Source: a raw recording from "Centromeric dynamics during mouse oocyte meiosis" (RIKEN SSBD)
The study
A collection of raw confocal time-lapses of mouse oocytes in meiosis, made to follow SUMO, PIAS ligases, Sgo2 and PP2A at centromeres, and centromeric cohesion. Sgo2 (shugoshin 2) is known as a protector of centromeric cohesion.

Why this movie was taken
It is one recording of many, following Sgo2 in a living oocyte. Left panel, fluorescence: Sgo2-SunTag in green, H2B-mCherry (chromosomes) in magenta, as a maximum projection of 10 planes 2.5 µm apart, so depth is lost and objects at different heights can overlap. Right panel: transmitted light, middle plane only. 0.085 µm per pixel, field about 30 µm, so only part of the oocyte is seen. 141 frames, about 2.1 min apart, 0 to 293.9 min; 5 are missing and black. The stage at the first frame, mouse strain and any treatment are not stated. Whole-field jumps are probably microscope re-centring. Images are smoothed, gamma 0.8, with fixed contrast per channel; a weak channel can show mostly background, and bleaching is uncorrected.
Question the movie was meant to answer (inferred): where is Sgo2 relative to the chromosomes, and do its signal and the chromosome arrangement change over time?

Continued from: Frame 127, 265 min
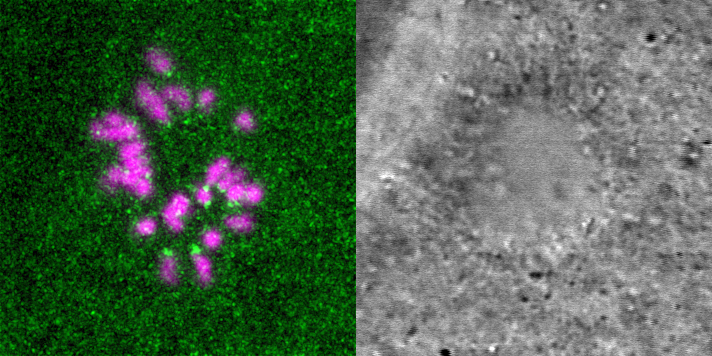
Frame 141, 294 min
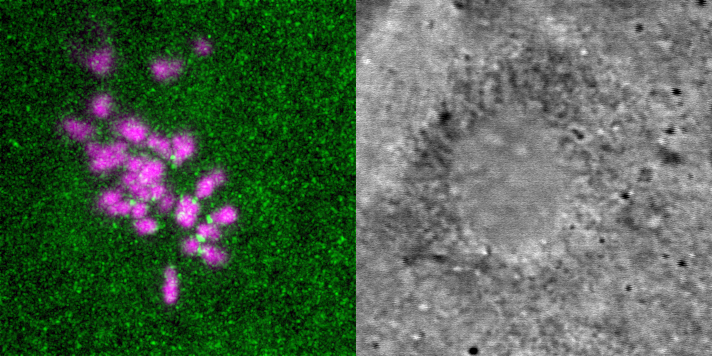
The oocyte's retained chromosomes fold back over the presumed spindle, so the ring at 265 min was transient. The opening narrows gradually, then closes quickly between 290 and 294 min, leaving a dense group about 20 µm long slanting across the granule-free zone. Chromosomes may be congressing within a spindle that is still organising, but rolling of the whole set or a depth change could also overlay them, and the lobe boundary blurs at the same time. A rod at one end and several bodies at the other remain apart, so no metaphase II plate is established by the end of the recording.

Sgo2 brightens at rod ends and junctions around 290 min and is still there at 294 min. At 279 and 290 min a focus links two rods end to end, as in a dyad held at its centromeres with splayed arms, though neighbouring dyads could touch similarly. Cohesion protection therefore probably persists here; nothing resembles anaphase II.

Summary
The oocyte separates homologues in meiosis I while Sgo2, in other work, brings PP2A to centromeres and protects the cohesin holding sister chromatids together. From 0 to 25 min about twenty rounded bivalents shuffle within a broad disc, probably a metaphase I plate seen nearly end-on, and one outlier joins them by 21–23 min. Between 27 and 34 min they resolve into rods and part into two groups about 14 µm apart, so anaphase I is likely. The surface buckles at 34 min and folds inward at 36–38 min near the space between the groups, probably the cleavage furrow. One set clusters by 44 min, nears the cortex at 52 min and occupies a lobe, probably the first polar body, though abscission is unproven. From 101 to 151 min these chromosomes individualise again, regain Sgo2 from 118 min, then scatter over almost 30 µm by 214 min. The other set, probably retained by the oocyte, enters view from 195–208 min. It rings a granule-free zone, probably a spindle, at 258–265 min and folds over it by 294 min, with Sgo2 still present and no established metaphase II plate.

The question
This movie answers the question partly. Sgo2 sits in foci on the chromosomes, about half at their edges and half overlying them, and paired foci at 4, 8 and 13 min fit the two homologous centromeres of a bivalent. Foci halve from 27 to 29 min as chromosomes separate, and none is convincing from 44 to 76 min. They reappear at 118 min in the lobe, about 90 min after separation began. In the retained set they mark rod ends and junctions from 227 to 294 min, often facing inward at 265 min. Sgo2 therefore appears to leave and return as chromosomes separate, cluster and individualise. Three other recordings of the series agree: foci drop at anaphase, including in one where the plate is seen side-on, and in the two that follow the retained set they return at a similar delay. Without a centromere marker, the exact site is inferred; depth changes and tight packing prevent a firm measure of loss, and here the retained set was unseen between divisions.

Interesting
The lobe's chromosomes regain Sgo2 at 118–132 min, then scatter, show few foci from 189 min, and resolve into about twenty-five to thirty bodies by 202–214 min, more than twenty dyads. The lobe may re-enter an M-phase-like state but lack enough Sgo2 or spindle function, so sisters come apart. I am fairly sure of the return and scattering, less sure of the later loss and the count. In two other recordings of the series the lobe's chromosomes also carry few foci while the retained set beside them is brightly marked, so bleaching alone is an unlikely cause. Fixed staining for Sgo2, Rec8, centromeres and tubulin in both compartments would test it.

The last outlying bivalent reaches the group at 21–23 min, only about 4–8 min before the homologues separate. This may be the checkpoint releasing anaphase once the last bivalent aligns, but the order could be chance, and the outlier is lost from view at 25 min. Confidence is low; three-dimensional kinetochore tracking with a separase sensor would test it.

The retained chromosomes ring a granule-free zone at 258–265 min, then fold over it. This may be a prometaphase belt around a young spindle, as known from meiosis I. Confidence is moderate to low, since rolling could mimic it; three-dimensional imaging with labelled microtubules would decide.

